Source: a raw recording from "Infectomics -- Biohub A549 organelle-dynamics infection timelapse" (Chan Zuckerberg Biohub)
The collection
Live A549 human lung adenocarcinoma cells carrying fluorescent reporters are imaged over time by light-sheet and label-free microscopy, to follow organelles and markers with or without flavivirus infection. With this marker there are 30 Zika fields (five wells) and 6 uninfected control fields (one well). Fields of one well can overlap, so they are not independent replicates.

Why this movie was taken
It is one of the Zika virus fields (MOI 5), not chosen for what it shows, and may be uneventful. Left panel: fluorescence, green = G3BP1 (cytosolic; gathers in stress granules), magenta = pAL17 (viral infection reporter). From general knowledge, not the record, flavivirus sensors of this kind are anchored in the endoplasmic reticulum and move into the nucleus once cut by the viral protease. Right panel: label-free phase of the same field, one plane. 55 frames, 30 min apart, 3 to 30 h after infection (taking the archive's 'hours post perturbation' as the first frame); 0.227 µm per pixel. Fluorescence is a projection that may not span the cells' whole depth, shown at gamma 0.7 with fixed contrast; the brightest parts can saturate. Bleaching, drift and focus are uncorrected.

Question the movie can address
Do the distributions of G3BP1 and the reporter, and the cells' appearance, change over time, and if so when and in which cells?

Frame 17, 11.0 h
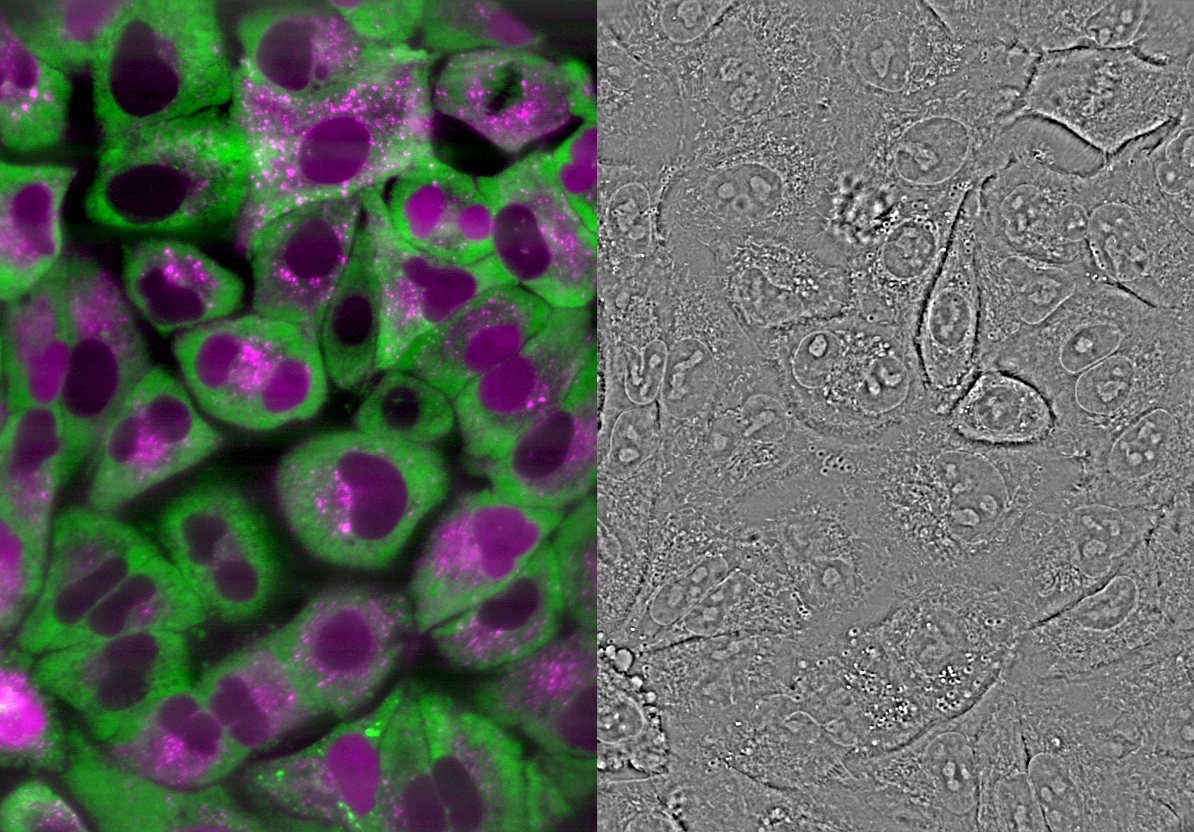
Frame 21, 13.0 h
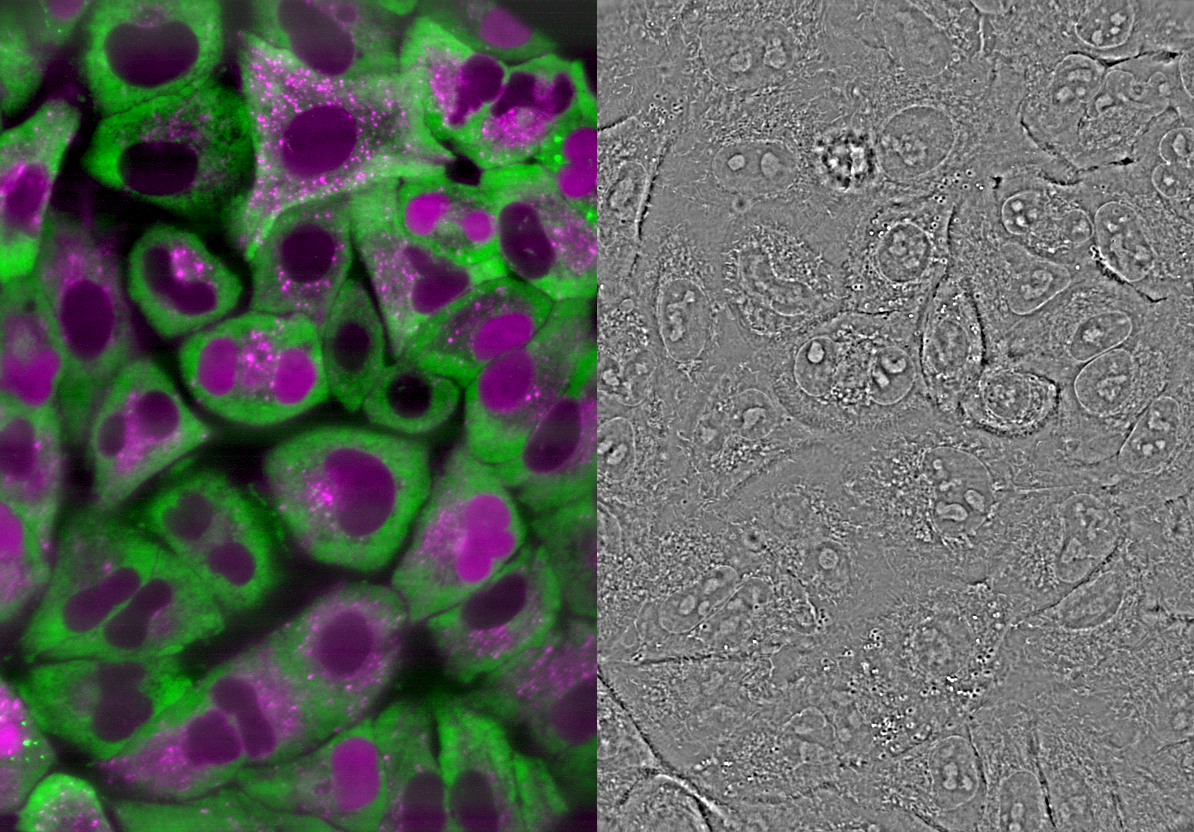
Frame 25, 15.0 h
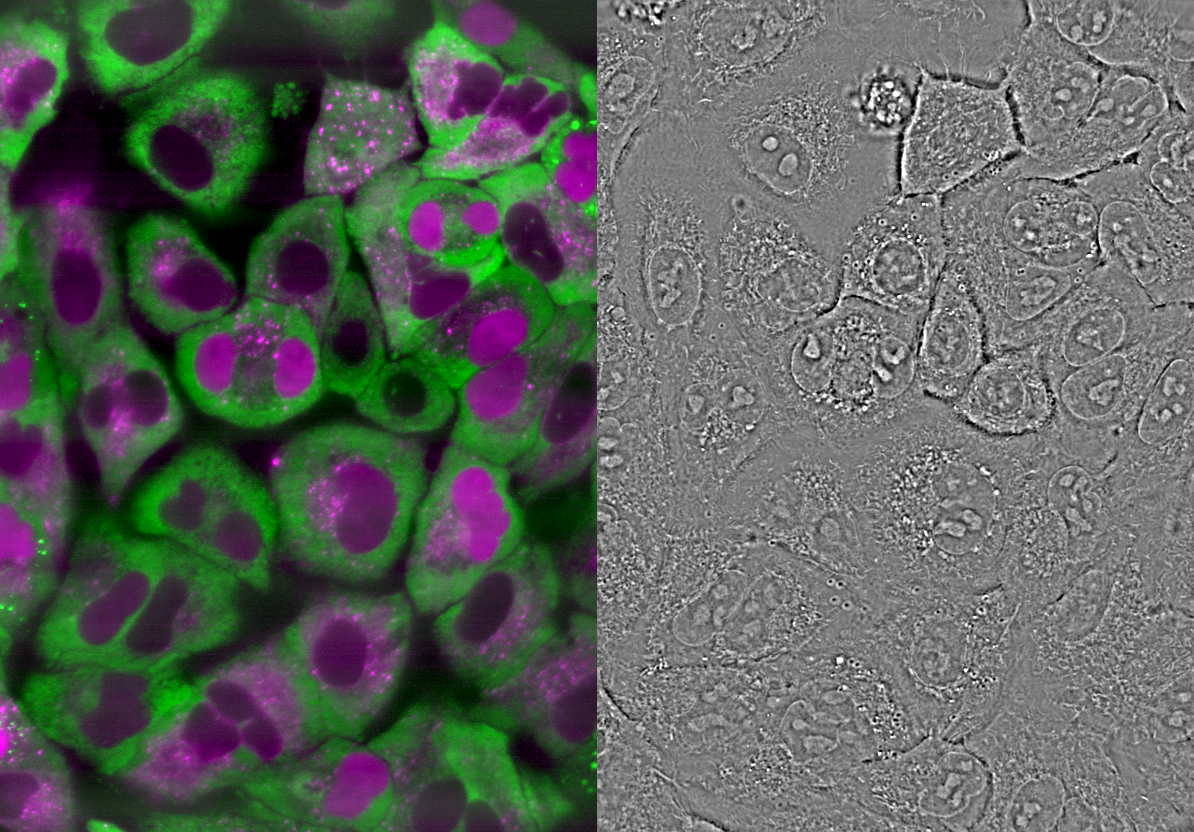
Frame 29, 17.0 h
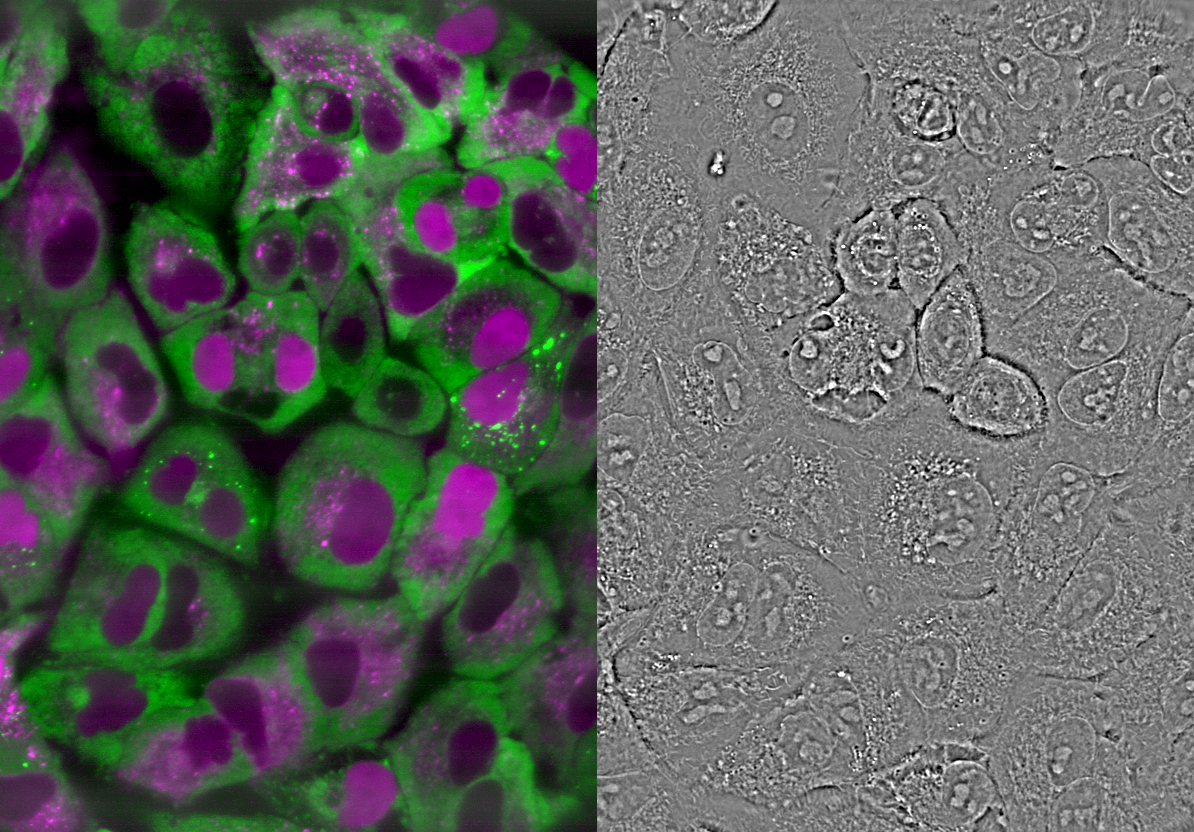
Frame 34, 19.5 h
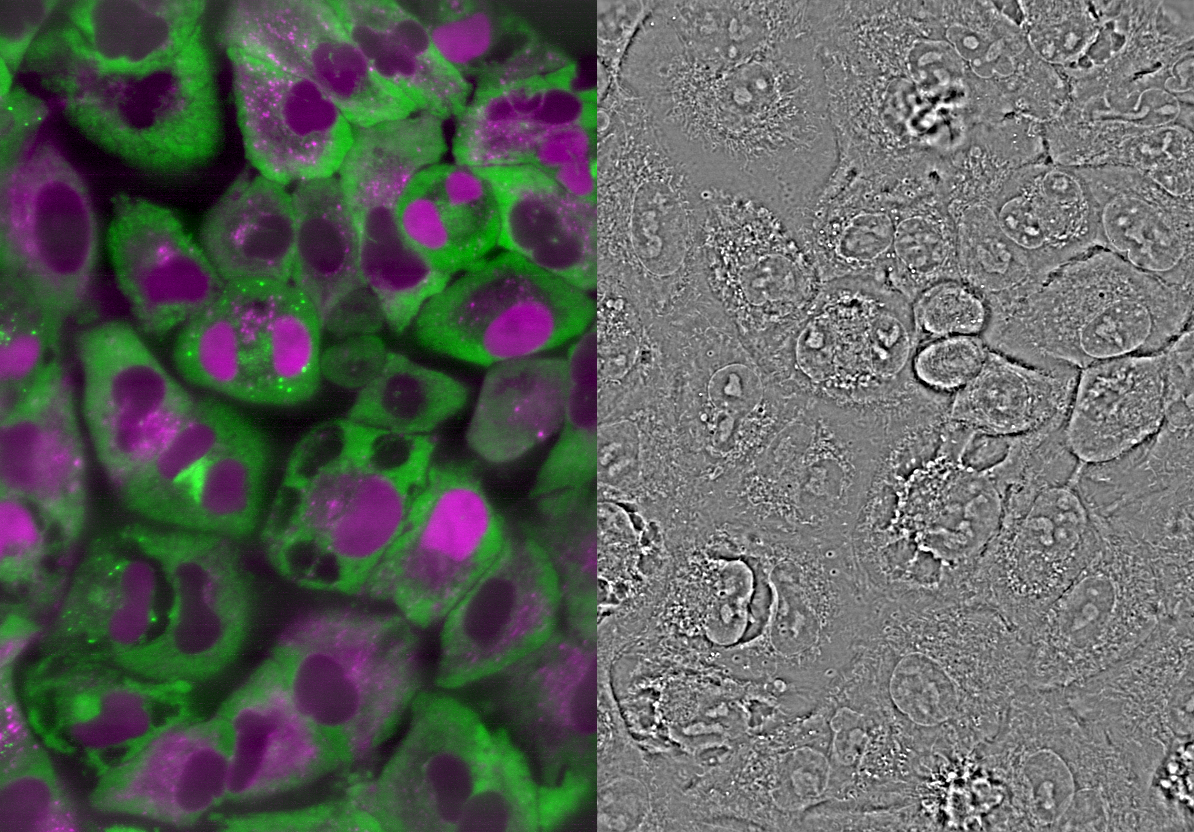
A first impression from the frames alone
The same internuclear zone first excludes G3BP1, then becomes G3BP1-rich. Seen: in both cells a zone between the pAL17-bright nuclei is poorer in G3BP1 than the surrounding cytoplasm for hours. It then becomes richer than its surroundings, by 19.0 h in the larger cell and by 21.5-22.0 h in the small one. Known: flavivirus replication membranes gather beside the nucleus, and G3BP1 has been reported in Zika replication sites. Inference: this may be one compartment that matures, with packed membrane excluding cytosol first and viral RNA or protein recruiting G3BP1 later. The notes describe the poor zone and the rich patch, but not that one replaces the other in the same place.

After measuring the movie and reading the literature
Zika-infected cells: G3BP1-poor zone later fills up
In seven selected Zika-infected lung cells, an area beside the nucleus that first held little of the stress-granule protein G3BP1 later concentrated it, and no such patch was seen by eye in two uninfected fields.

G3BP1 is a cytosolic RNA-binding protein that builds stress granules. The first reader proposed that, in two binucleate Zika-infected cells, the zone between the nuclei first lacks G3BP1 and later becomes rich in it.

What could not be tested comes first. No viral, ER or RNA marker was imaged, only a projection was available, and both control fields come from one well. An automatic score favoured infected cells in frames 28-40 (25 of 279 nuclei against 2 of 190) but went the other way earlier and later. Its control hits were crowded cytoplasm rather than compact bodies. Absence in controls therefore rests on unblinded inspection of two fields, and the control binucleate measurement was incomplete.

The observation itself holds. With frames aligned on the nuclei, G3BP1 in the large cell's zone was 0.32 of the surrounding cytoplasm at 15 h, 1.51 at 19 h and 0.73 at 20 h. The small cell went from 0.38 at 9 h to 1.65 at 21 h and 0.49 at 24 h. A third binucleate cell went from 0.52 at 13 h to 3.68 at 18.5 h and was fragmenting by 20.5 h. That is 3 of 3 tracked cells, chosen because they showed a patch. Four more, in two other wells and including mononucleate cells, show the same order by eye. It is not universal: one reporter-positive neighbour stays poor to at least 24 h, and a fourth binucleate cell forms its patch beside one nucleus, not in the internuclear strip.

Could the projection have made it? Thickness is unlikely in two cells, where the reporter in the same zone stayed flat or fell as G3BP1 rose; in the third the reporter rose too, though less. Surrounding G3BP1 also fell, which inflates the ratios, but mean zone G3BP1 rose in absolute terms in all three. A patch at another depth cannot be excluded.

The cause is inferred. Zika gathers ER into perinuclear replication compartments at about these times, and G3BP1 has been found at Zika replication sites in fixed cells. Uninfected cells have G3BP1-poor perinuclear zones too, so the early phase is at least partly ordinary organelle crowding. Exchange with stress granules is suggested in two cells and not in the small one. A late condensate in a failing cell remains a serious rival.

No paper accompanies the data. Against the nearest opened paper, PMC6613768, what is left as new is the order in single living cells, within a limited search. Staining for dsRNA, NS3 and ER in each phase, with z-stacks and blinded control counts, would decide.

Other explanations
1. Ordinary organelle zone, plus a late G3BP1 condensate formed there with no role for viral membrane (stress or pre-death), 0.35. For: control zones are poor too; large and third cells break down within about 3 h of their peak. Against: one B6 patch persists about 11 h in a living cell.
2. Exchange with stress granules, 0.25, compatible with the main explanation. For: puncta 21 to 6 as the third-cell patch rises (16.5 to 17.5 h); 4 to 12 as the large-cell patch falls (19.0 to 19.5 h). Against: in the small cell puncta are 7 at the peak and 7-10 later, with no clear exchange; the large cell had 6 puncta at 16.5 h with no patch.
3. Thickness or projection brightening, 0.07. Against: reporter in the zone does not rise in two of three cells. For: it does in the third.
4. Patch lies at a different depth from the poor zone, 0.15. Untestable in a projection.
5. Binucleate geometry, 0.05. Against: mononucleate infected cells do it. Control test incomplete: one pair stayed 0.31-0.54 but was tracked only to frame 25 (15 h), before most patches; one reached 1.25 (90th percentile 2.21) with track gaps in a crowded field; one was not tracked.

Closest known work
NEAREST, opened: PMC6613768. Fixed Huh7 cells 1 day after Zika infection at MOI 5: G3BP1 colocalises strongly with dsRNA, partly with NS5, also with envelope protein, and sediments with replication complexes. Same: G3BP1 at Zika replication sites. New here: the order in single living cells (poor, then rich, then lost in two cells).
PMC10754076, opened: live ER convergence into perinuclear Zika replication compartments in HeLa. Same: place and rough timing. Differs: no G3BP1 result in the passages read.
PMC10830107, passages read: Zika RNA is prone to G3BP1-dependent condensation, which correlates with disrupted replication organelles; G3BP1 is excluded from the SARS-CoV-2 replication organelle. Both states are known; a switch in one Zika-infected cell is not described in those passages.
PMC5915449 (abstract only): progressive perinuclear Zika factory. PMC7708840 (abstract only): dense central ER matrix in Zika infection.

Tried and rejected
AUTOMATIC INFECTED-VERSUS-CONTROL TEST, nuclei with score above 1.5. Frames 28-40: Zika 25 of 279, control 2 of 190, in favour. Frames 16-27: Zika 13 of 317, control 12 of 137, against. Frames 41-55: Zika 4 of 247, control 10 of 261, against. High-scoring control crops are crowded or bright-edged cytoplasm, not compact bodies, so the score is not specific; it neither proves nor refutes the difference. An earlier detector gave 225 tracks in the main field alone and was dropped.
CONTROL PAIRS: incomplete, as stated under rivals; the script stopped before its pictures were saved.
REPORTER TIMING: nuclear pAL17 rises many hours before the patch in the large and small cells, but is weak in the third cell, which has the strongest patch. No fixed link.
PHASE: granular zone, no feature marking the switch.

